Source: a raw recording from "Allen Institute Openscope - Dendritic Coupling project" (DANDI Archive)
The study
Awake, head-fixed mice, free to run on a wheel, watch a screen while a two-photon mesoscope records two depths of visual cortex at once. The project asks whether coupling between apical dendrites and cell bodies depends on how well visual input matches predictions. Mice are habituated to regular sequences; later sessions violate them.

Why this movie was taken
It is one recording of many, not chosen for what it shows, and may be uneventful. Male mouse 644972 (Rbp4-Cre;Camk2a-tTA;Ai93, 154 days old), primary visual cortex; layer 5 pyramidal neurons express GCaMP6f, which brightens as calcium rises with activity. Left: nominal depth 15 µm, aimed at apical dendrites. Right: 291 µm, aimed at cell bodies. Bright cells can ghost at the same spot in the other panel. Blank screen 0–9.8 s; then regular Gabor sequences to 50.1 s (four 0.3 s images, 0.3 s blank, every 1.5 s), no violations. Mean running speed is listed as 0 cm/s throughout. The 160 frames are about 0.32 s apart, each averaging three raw frames (9.5 Hz), so fast changes are blurred. The authors motion-corrected and denoised the data; contrast is fixed separately per panel (gamma 0.7). Scale not recorded; orientation may be rotated or mirrored.

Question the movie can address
What activity, if any, appears in each plane during blank screen and Gabor sequences, and is it related between planes or to the stimulus?

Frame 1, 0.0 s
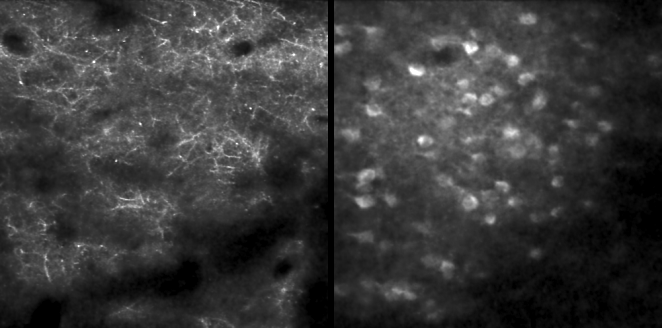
Layer 5 pyramidal neurons collect input at two distant sites: basal dendrites near the cell body, which receive much of the feedforward and local drive, and an apical tuft in layer 1, where feedback from higher areas arrives. In other work, voltage-gated sodium and calcium channels carry signals both ways along the apical trunk: somatic spikes travel back into the tuft, and strong tuft input can trigger dendritic calcium spikes that promote bursts. GCaMP6f reports the calcium that enters, so this recording can ask whether tufts and somata become active together, first without patterned input and then during familiar Gabor sequences.

At present the mouse sits still before a blank screen. Near the surface, fine branching processes, probably tuft branches of many intermingled neurons, form patches of mesh interrupted by unlabelled blood vessels, which also shade tissue. In the deeper plane lie scattered somata, several of them rings because GCaMP is largely kept out of the nucleus. A few somata are much brighter than their neighbours, but one frame cannot separate recent spiking from higher indicator expression or better focus. Nor can individual branches be assigned to their parent somata, since the connecting trunks lie between the planes.

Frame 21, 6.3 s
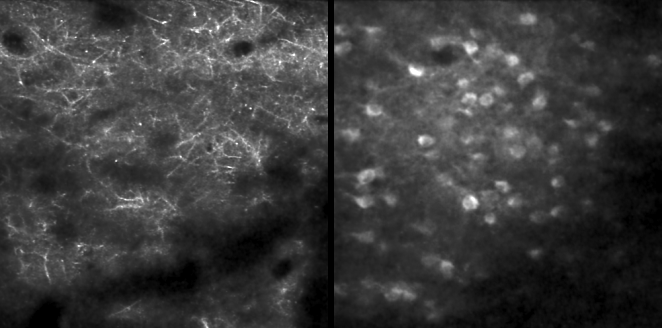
Without patterned input, single layer 5 neurons fire on their own, as cortex does in quiet wakefulness, when ongoing synaptic input occasionally drives a cell to threshold. They take turns. A peripheral soma more than doubles its signal at 0.3 s and has mostly settled by about 1.5 s; a soma beside an apposed pair flares at 4.4 s; and a ring-shaped soma rises from 5.0 s to a peak at 5.4 s, until even its nuclear region is obscured. It still holds about a third of extra signal at 6.3 s. Such fast rises and slower falls fit short bursts of spikes, with calcium then being cleared. Most neighbours stay dim, so these are not population-wide events.

In the tuft plane, a segment at the field's edge brightens at 4.1 s. A forked dendrite and a second, separate stretch then rise together from 5.0 s, peak at 5.4 s and largely fade by 6.0 s. Their calcium could come from backpropagating spikes or a dendritic event. They lie away from the active soma's matching spot, so they are not ghosts; the shared timing permits, but does not show, a common parent cell.

The crescent-shaped soma stays bright throughout, suggesting high resting fluorescence rather than a recent burst, while another initially bright soma gradually dims.

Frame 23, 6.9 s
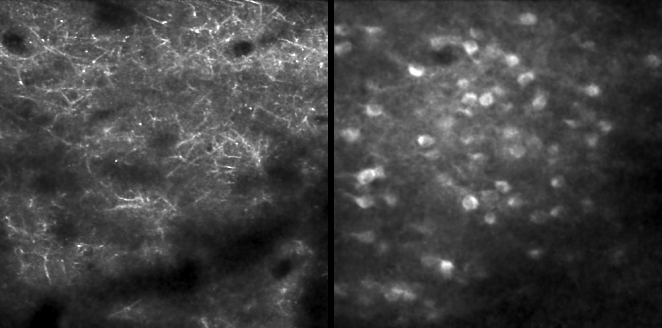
A shared bout of activity now passes through the labelled network, although the screen is still blank. By 6.9 s the diffuse signal between identifiable cells has risen by about a quarter in both planes at once. It probably sums calcium in many unresolved dendrites, axons and out-of-focus cells; other V1 work also finds neuropil activity coherent over long distances [PMC5519560]. A small focus change could add to it, but the crescent-shaped soma brightens far less than its surroundings, so a simple change in illumination fits poorly.

On top of this rise, a scattered subset of somata responds strongly. A soma at the edge of the field peaks at 6.6 s while another far from it is still climbing; by 6.9 s that second cell, a barely visible peripheral soma, a ring-shaped cell and a closely apposed pair have all brightened. A brief wave of shared internal input, pushing only some cells past threshold, would explain both the broad and the sparse parts.

The tuft plane takes part. A branch at its margin roughly doubles in brightness at 6.6 s, just before the somatic peak, and the whole mesh brightens. Tufts and somata therefore share this episode, though no branch can be assigned to an active cell.

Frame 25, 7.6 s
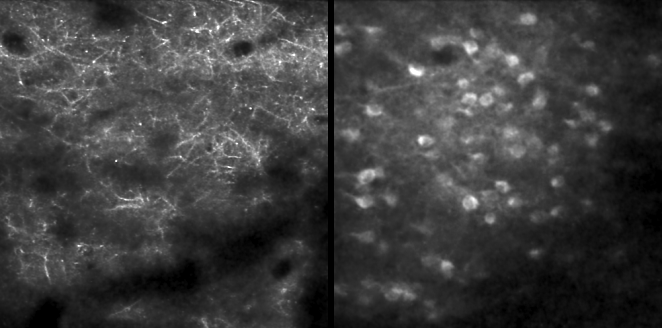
The shared bout of activity is ending, and calcium is being cleared from layer 5 somata, probably by pumps, exchangers and uptake into internal stores. The ring-shaped cell touching a dimmer neighbour has already lost more than half its extra signal at 7.2 s and falls further by 7.6 s. The soma at the field's edge and the closely apposed pair sink more gradually. One peripheral soma is slightly later than the rest, peaking at 7.2 s and losing about half its extra signal by 7.6 s. A decline over roughly half a second fits GCaMP6f after short bursts; sustained firing would have kept these cells bright. The reporter lags calcium, so spiking probably stopped before the fluorescence fell.

The crescent-shaped soma stays bright while these cells fade, which further supports high resting fluorescence in that cell. One small soma within the cluster instead rises through 7.6 s, so not every cell has fallen silent.

The diffuse signal drops in parallel in both planes, from about a quarter above its usual level at 6.9 s to roughly half that at 7.6 s. The tuft mesh therefore recovers together with the somata, as expected if both reflected the same internally generated episode. With the screen still blank, Gabor images cannot explain it.

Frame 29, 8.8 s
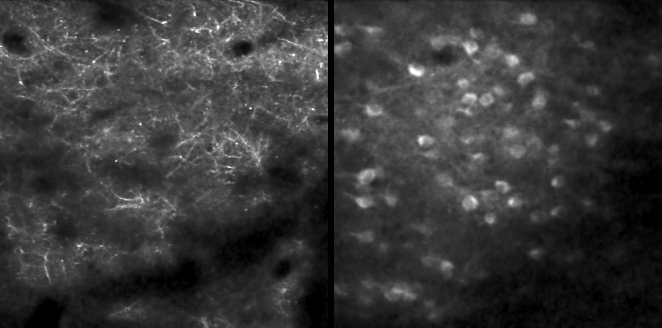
Layer 5 neurons keep firing sparsely and out of step before the blank screen, which looks more like individual cells reaching threshold than another shared wave. One small soma in the labelled cluster is bright at 7.6 s and fades through 8.2 s. As it falls, two others rise together at 7.9 s: one beside a ring-shaped neighbour, the other near the cluster's margin. Both lose about a quarter of their extra signal by 8.2 s. The first is then near baseline by 8.8 s, while the dim marginal cell still holds some, perhaps because it fired more spikes or took in more calcium. The ring-shaped neighbour stays steady, so simple adjacency does not recruit it. The diffuse signal left from the earlier episode also returns to its usual level by 8.8 s in both planes.

In the tuft plane, a short dendritic segment at the field's edge lights up only at 8.8 s, while the sampled somata are mostly quiet or dimming. No bright soma lies at the matching spot, so ghosting is unlikely. Its calcium could reflect local dendritic input or backpropagating spikes from an unsampled cell.

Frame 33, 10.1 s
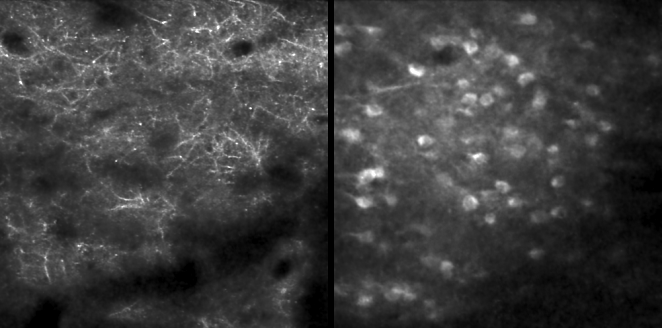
The Gabor sequence has just begun, and a subset of layer 5 neurons becomes active together. From 9.1 to 9.5 s the somata are mostly quiet; by 10.1 s, about 0.3 s after onset, a dim cell touching a ring-shaped neighbour has doubled in brightness, and several scattered somata are brighter too. Visual drive reaches mouse V1 within roughly 0.1 s, so this timing suits an onset response in cells whose receptive fields or preferred orientations match the first image. Three of the somata are already rising in the frame labelled 9.8 s. That frame straddles stimulus onset, so it does not show that they fired before the images; but the diffuse deep signal was already climbing at 9.5 s, and the similar cluster at 6.9 s arose without a stimulus, so repeats are needed.

A straight process in the deeper plane also brightens at 10.1 s, probably a dendrite carrying calcium from its own cell's spikes or from local input. The same site near the surface shows no active branch, so this is not a ghost.

The tuft plane shows no flaring branch and little further diffuse change. Its edge segment stayed bright at 9.1 s and faded by 9.5 s, a real but brief dendritic event before the stimulus.

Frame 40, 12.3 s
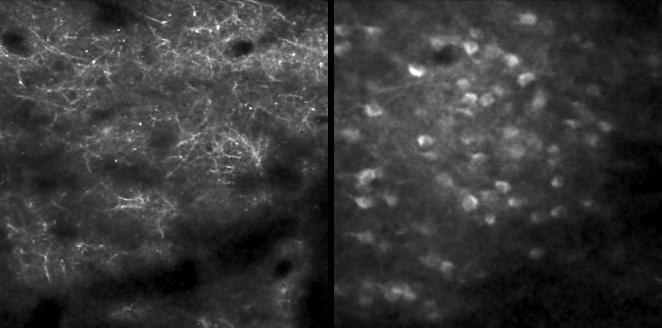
The burst that began with the first Gabor sequence runs its course and is not repeated with the second, which starts near 11.3 s. As the somata active at 10.1 s begin to dim, another layer 5 neuron fires strongly at 10.4 s, its calcium filling the whole cell body, and a dim soma at the cluster's margin rises more than threefold. Both have lost most of their extra signal by 11.3 s, so firing was brief. The diffuse deep signal peaks at the same time, about a quarter above its usual level, with a smaller rise in the tuft plane.

Through 12.3 s the earlier responders stay quiet; one dim peripheral soma more than doubles at 11.7 s and fades, alone. This weakens the reading of a reliable response to the first image. Rapid adaptation, or a transient response to the end of the long blank, could explain a single event, as could spontaneous firing.

The deep process peaks at 10.4 s, at about twice its resting brightness, and then fades, consistent with brief dendritic calcium entry. No soma clearly joined to it flares with it, so its parent cell is unidentified. No tuft branch shows a comparable transient, so coupling remains undemonstrated.

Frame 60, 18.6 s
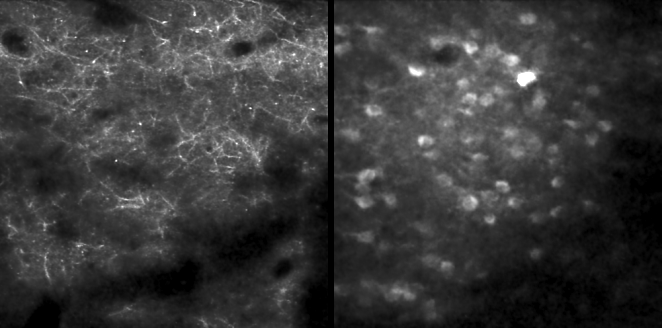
After a mostly quiet stretch, one layer 5 neuron produces the strongest somatic calcium signal of this interval. Its cup-shaped body had already shown a smaller transient, rising by about three quarters at 14.2 s and falling again by 14.8 s. It then stays near rest until 18.3 s, and by 18.6 s is bright throughout, nuclear region included, at more than twice its resting level. A rise within about 0.6 s in one cell, while its neighbours stay near their earlier levels, fits a high-frequency burst, perhaps helped by dendritic calcium spikes, though their involvement cannot be seen here.

Both transients begin near the last image of a sequence, so a delayed or image-specific response is possible. The same stage of the sequences between them passed without one, as at 15.4 s, so spontaneous firing fits as well. The repeated sequences bring no population response, further weakening the case for reliable onset drive at 10.1 s.

No tuft branch flares comparably with the burst. The diffuse signal of both planes instead dips together around 17.7 s, by about 14%, and has recovered by 18.6 s. This probably reflects a lull in shared background activity, with a small focus change a possible contributor.

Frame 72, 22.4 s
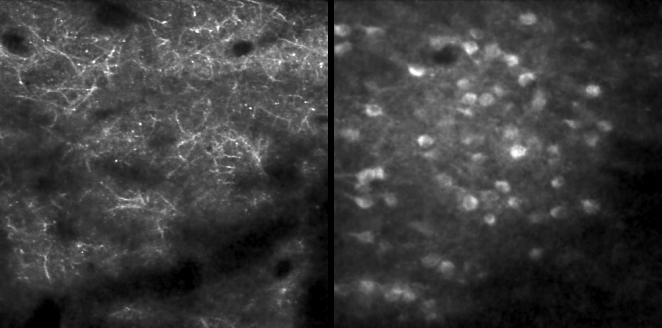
Tuft and somatic activity now coincide, with the mouse still and a familiar Gabor sequence under way. By 22.4 s several long branches near the surface, dim at 21.7 s, light up together along much of their length. A soma deep in the cluster flares as well, as do others at its margins; one marginal cell and an apposed group across the field were already rising at 21.7 s. The somata at the tuft's matching spot hold steady, so ghosting is unlikely. Backpropagating spikes or a dendritic calcium spike could fill several branches at once, but their parent cell is unknown, so shared input to different neurons fits equally well.

The sequence began near 21.8 s, so visual drive may contribute, but the sampled frames of the two preceding sequences show no similar group event.

Earlier, the strongly active cup-shaped soma took nearly two seconds to recover, probably because it cleared a large calcium load or kept spiking. A soma near the vessel fired alone at 21.1 s and faded by 21.7 s.

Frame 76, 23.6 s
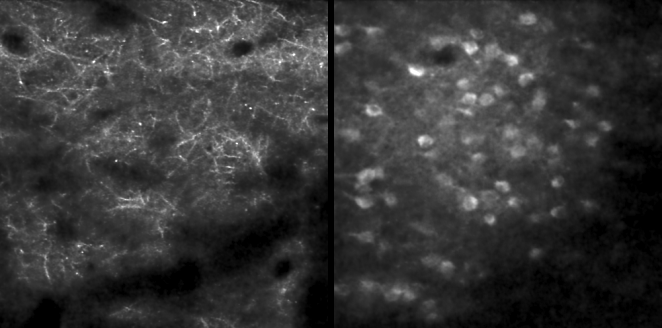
The shared tuft–soma episode ends as calcium is cleared from both compartments. The soma deep in the cluster loses most of its signal between 22.4 and 22.7 s and is near its earlier level by 23.0 s, which fits one short burst. The marginal cells fade more gradually: one settles by about 23.3 s, while another is still dimming toward background at 23.6 s. One soma at the field's edge is later than the rest, peaking at 22.7 s and falling within a frame. Small differences in spike number, calcium load or buffering could explain this spread. The apposed group also dims.

The long tuft branches lose roughly two thirds of their extra signal in a single frame, by 22.7 s, and then merge into the surrounding mesh. They fall about as fast as the quickest soma and faster than the marginal ones, as expected for thin dendrites after brief calcium entry. Their decline alongside the somata is compatible with linked activity, but similar clearance would occur in unrelated cells too, so parentage remains unresolved.

A new sequence began near 23.3 s, yet no group of somata or branches has flared by 23.6 s. This argues against a reliable early response to the first image.

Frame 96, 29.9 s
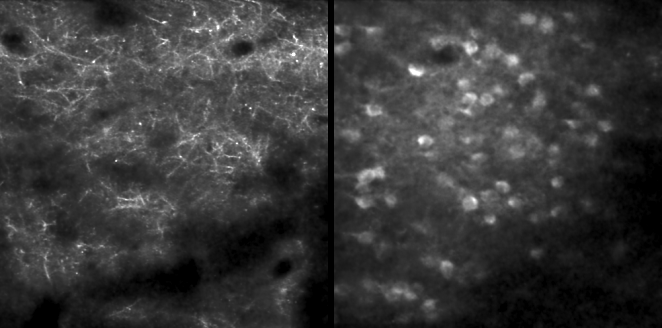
Tuft and somatic activity coincide again, and this time the tuft event is the strongest so far. A star-shaped dendritic branch point and a second short segment at the field's edge begin to light up at 27.4 s and peak at 27.7 s. Two peripheral somata flare with them: one starts slightly ahead of the dendrites and peaks at 27.4 s, the other peaks at 27.7 s. Neither lies at a dendrite's matching spot, so ghosting is unlikely. The intense, compact tuft signal fits a dendritic calcium spike or a backpropagating burst, and shared input to separate cells remains possible. The dendrites and the earlier soma are near baseline by 28.4 s; the other soma still holds extra calcium at 29.9 s, probably after a larger load.

A third soma fires on its own, at 26.5 s and more strongly at 28.7 s, as spontaneous firing would allow.

At 29.6–29.9 s a different tuft branch, near the opposite edge, doubles in brightness, and several scattered somata, including one in the apposed group, rise with it. The phase resembles that of the 22.4 s event, which makes a visual contribution possible, but the same phase passed without such a group at 26.8 s, and the earlier tuft event fell at the close of a sequence. Stimulus locking therefore remains weak.

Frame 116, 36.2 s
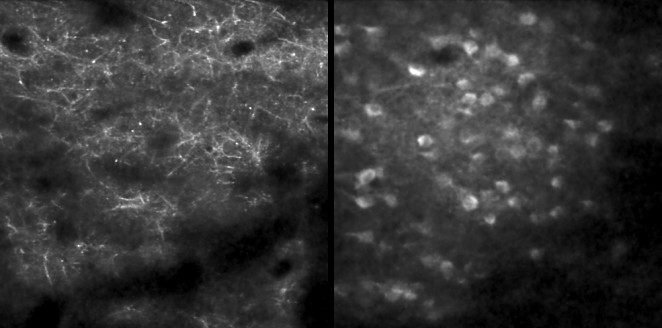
A tuft dendrite now produces one of the strongest calcium events yet, while the sampled somata stay mostly quiet. At 35.3 s a branch point, a curved process and a short segment at the field's edge, all quiet one frame before, flare together to about twice their resting brightness; they hold through 35.6 s and are near baseline by 35.9 s. Calcium filling several nearby branches fits a dendritic spike or backpropagating burst in one tuft. In other V1 work almost every tuft transient was also seen in its soma [PMC6974354], so the parent soma probably lies outside the deep plane, and this does not prove dendrite-only activity.

A compact bundle of other branches brightened more modestly at 34.0–34.4 s. The ring-shaped soma that fired at 5.4 s rose one frame later, at 34.7 s, a loose pairing that may be chance. At 32.5 s a very dim peripheral soma flared alone to several times its resting level.

The branches active at 35.3 s lie far from those active at 27.7 s, so a different tuft, and probably a different cell, is involved. Both events fall near a sequence boundary, but similar boundaries, including 30.9 s, are quiet, so reliable stimulus drive is not shown. The scattered somata active at 29.9 s had largely settled by 30.9 s.

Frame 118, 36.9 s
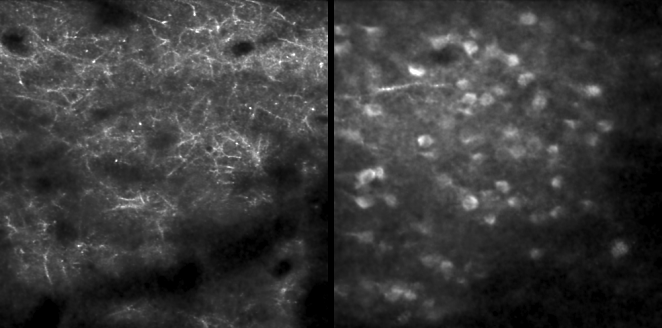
A small group of layer 5 neurons becomes active again, and one cell now lights up with its dendrites. The deep-plane process seen at 10.1 s strengthens slightly at 36.6 s and sharply at 36.9 s, along two nearly aligned stretches. This time a faint, rounded soma near its thick end brightens with it, and several finer branches in the tissue around them appear. The process bends toward that soma at its near end, so they probably belong together: a pyramidal neuron slightly out of focus, with calcium entering the cell body and dendrites as it fires. No matching branches flare near the surface, so this is not a ghost.

The dim cell touching a ring-shaped neighbour brightens too, as it did at 10.1 s, along with two peripheral somata. But that dim cell also rose at 6.9, 22.1 and 29.9 s without the process, so the pairing looks like loose shared input rather than one cell.

A sequence began near 36.8 s, but the process and one peripheral soma were already rising in the preceding frame. With little time for visual drive, spontaneous activity is at least as plausible. No tuft branch flares, so this group has no visible tuft counterpart.

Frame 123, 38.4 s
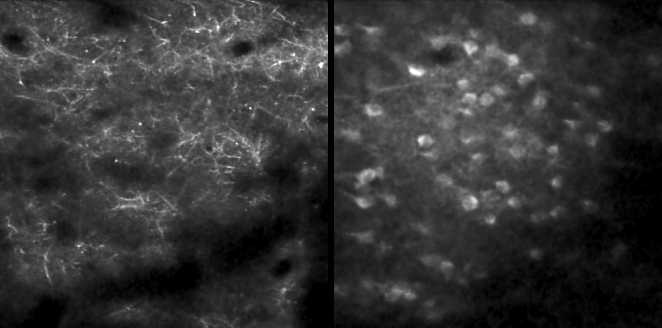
The active layer 5 group shuts down, and a separate tuft event follows it. The rounded soma beside the deep process reaches its peak at 37.2 s, at roughly four times its resting level, together with the process and its finer branches. The process loses half its extra signal by 37.5 s and most of it by 37.8 s, while the soma remains clearly raised at 38.1 s. Thin dendrites clear calcium faster than a cell body, which fits a single neuron firing a strong burst, but the soma–dendrite link still rests on proximity, shape and timing. The much weaker somatic rise when the process brightened at 10.4 s leaves room for a different parent, or for a more dendritic event then. The dim cell touching its ring-shaped neighbour and the two peripheral somata fade as well.

In the tuft plane, branches at the field's edge rise abruptly and peak at 38.1 s and are weakening by 38.4 s. No sampled soma flares with them, and the matching deep site is dark, so ghosting is unlikely. Dendritic spikes or backpropagation from an unsampled cell would fit. The event again falls near a sequence boundary, but many boundaries pass quietly, so stimulus locking remains unproven. By 38.4 s the diffuse signal has begun to fall in both planes.

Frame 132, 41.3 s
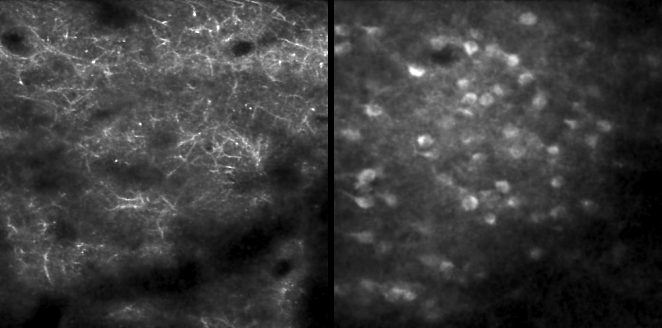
The layer 5 network falls into its quietest stretch. The diffuse signal drops in both planes to about 18% below its usual level around 39.1 s, probably because fewer unresolved processes are active, though a small focus change could contribute. The field-edge branches that peaked at 38.1 s are at baseline by 38.7 s.

At 39.7 s two short, roughly parallel segments beside the fan-shaped tuft brighten, and a third segment at the far edge of the field rises with them, peaking at 40.0 s; all are near baseline by 40.3 s. Neighbouring branches of the fan hold steady. A local dendritic spike or strong clustered input would fit, but branch-restricted events were rare in single V1 tufts [PMC6974354], so a cell with only those pieces in this thin plane is at least as likely. The distance of the third segment suggests more than one cell.

No sampled soma flares clearly with them, including at the matching deep sites, so ghosting is unlikely and coupling cannot be tested here. The event begins just before a sequence starts near 39.8 s. By 41.3 s, at another boundary, one soma brightens and the diffuse signal climbs in both planes, but that climb began in the preceding blank and none of these segments responds.

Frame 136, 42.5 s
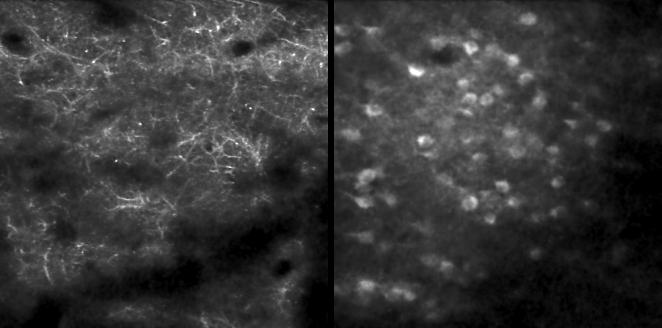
A broad rise in activity is followed by calcium entry into several tuft branches. From 41.0 to 41.6 s the diffuse signal climbs out of its trough in both planes, to about 16% above its usual level near the surface and 11% in the deep plane, much as it did at 6.9 s without any images. Then, about 0.6 s into the sequence that began near 41.3 s, the curved arm of the fan-shaped tuft, barely changed relative to its surroundings at 41.6 s, brightens sharply at 41.9 s, along with a group of short parallel branches below the fan and segments near the vessel. All weaken by 42.2 s and are at baseline by 42.5 s. A slight focus shift could add to this, but the unequal changes between neighbouring branches favour calcium entry. Because the branches are scattered and follow a plane-wide rise, shared input to several cells is plausible; dendritic spikes or backpropagation could also contribute.

No sampled soma peaks with the tufts. One at the cluster's margin was already bright at 41.3 s, peaked at 41.6 s and fades as the tufts peak. A peripheral soma rises from 42.2 s and peaks at 42.5 s. Neither timing demonstrates coupling. The phase matches the 22.4 s event, but that phase has often passed without one.

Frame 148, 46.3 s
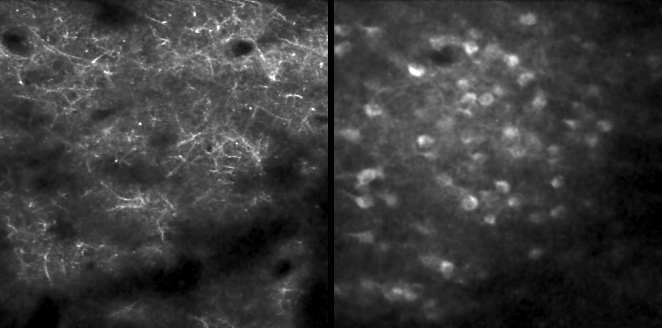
Tuft dendrites become active at two separate moments, and the second coincides with a somatic response. The peripheral soma that rose at 42.5 s loses most of its extra calcium by 43.5 s, while the diffuse signal dips again in both planes, and the tuft stays quiet through 44.4 s. At 45.1 s a short branching stretch beside the fan flares while most of the fan holds steady. It is near baseline by 45.7 s, with no clear somatic partner. This fits a local dendritic spike or, since branch-restricted events were rare in single V1 tufts [PMC6974354], firing of a cell only partly within this thin plane.

At 46.0 s, early in the next sequence, a peripheral soma brightens, and weaker tuft branches on opposite sides of the field rise with it. By 46.3 s that soma is already declining as a straight branch running from the vessel and a short separate segment reach twice their resting brightness; a soma within the main cluster also rises slightly. Their matching sites lack corresponding flares, so ghosting is unlikely. Shared input or a common parent could explain the coincidence, with the soma leading the main branch by about one frame.

The phase is near that of the 22.4 and 41.9 s events. That recurrence is suggestive, but different branches respond and many such phases were quiet.

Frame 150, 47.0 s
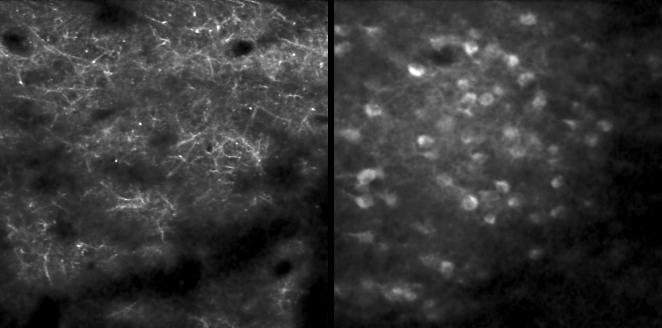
The paired tuft and somatic event is over, and calcium is cleared from both compartments while images are still being shown. The straight branch running from the vessel loses about half of its extra signal by 46.6 s and merges into the surrounding mesh by 47.0 s; the short separate segment drops faster but then remains slightly raised. The peripheral soma and the soma within the main cluster fade over the same frames. The diffuse signal sinks a little in both planes by 47.0 s.

This shared decline fits one brief bout of firing or dendritic spiking, without sustained input. Thin dendrites can clear calcium quickly because they have much membrane for their volume, but at this frame rate GCaMP6f decay hides any consistent difference from the somata. Similar decay would also occur in unrelated cells, so parentage stays open.

The sequence's third and fourth images bring no new group of responders, so visual drive, if it contributed, was transient.

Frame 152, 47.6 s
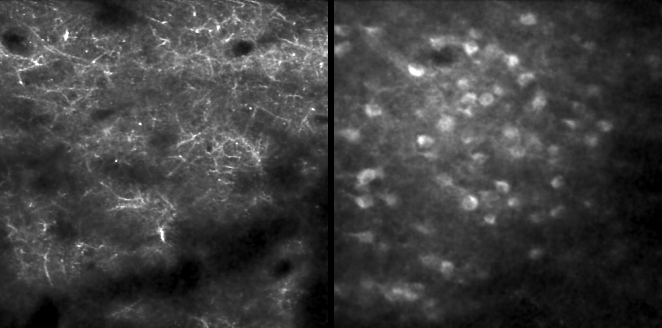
Tuft and somatic activity coincide once more, this time within a broad rise of activity in both planes. A short dendritic stretch at the vessel-side end of the lower branch bundle begins to brighten at 47.3 s and more than triples by 47.6 s. Across the field a branching dendrite, equally extensive, and a compact segment near it more than double in the same frame. In the deep plane, a round soma that had stayed near rest through 47.3 s fills with calcium, nuclear region included, which fits a fresh burst. The sites do not match between planes, so ghosting is unlikely. Shared input or a common parent could link some of them.

A broad process meeting the crescent-shaped soma also strengthens by nearly half, and the diffuse signal rises by about 17% in both planes. This is probably combined calcium in many unresolved dendrites and axons, although a small focus shift could contribute. The crescent-shaped soma is so bright that its strongest part would hide any added signal.

The sequence began near 47.3 s, so an early visual response is possible, as at 10.1 s. The first tuft stretch rises in the frame that spans this onset, leaving little time for visual drive, and most similar onsets were quiet.

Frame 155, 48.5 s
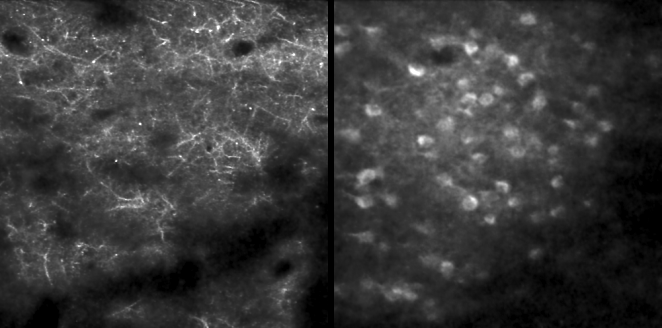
The mixed tuft and somatic activity dies away while the later images of the sequence are still being shown, and the compartments recover at different speeds. The dendritic stretch at the end of the lower branch bundle loses more than half its flare within one frame, by 47.9 s, and most of the rest by 48.2 s; the branching dendrite across the field follows a similar course, and the compact segment beside it fades a little more slowly. The round soma dims progressively and still holds about half its extra signal at 48.5 s. Thin dendrites probably clear calcium faster because they have more membrane per volume, but the soma may also have taken in more calcium or fired longer, and the two need not share a parent.

The broad process meeting the crescent-shaped soma is back near its earlier level by 48.5 s, as the diffuse signal settles in both planes. That soma and its neighbours keep their outlines, so falling calcium fits better than a focus shift. The process may be a slightly out-of-focus dendrite, but its link to the soma is unproven.

No new group of responders follows the later images, so any visual drive was brief. Only at 48.5 s does one new dendrite at the field's edge begin to rise.

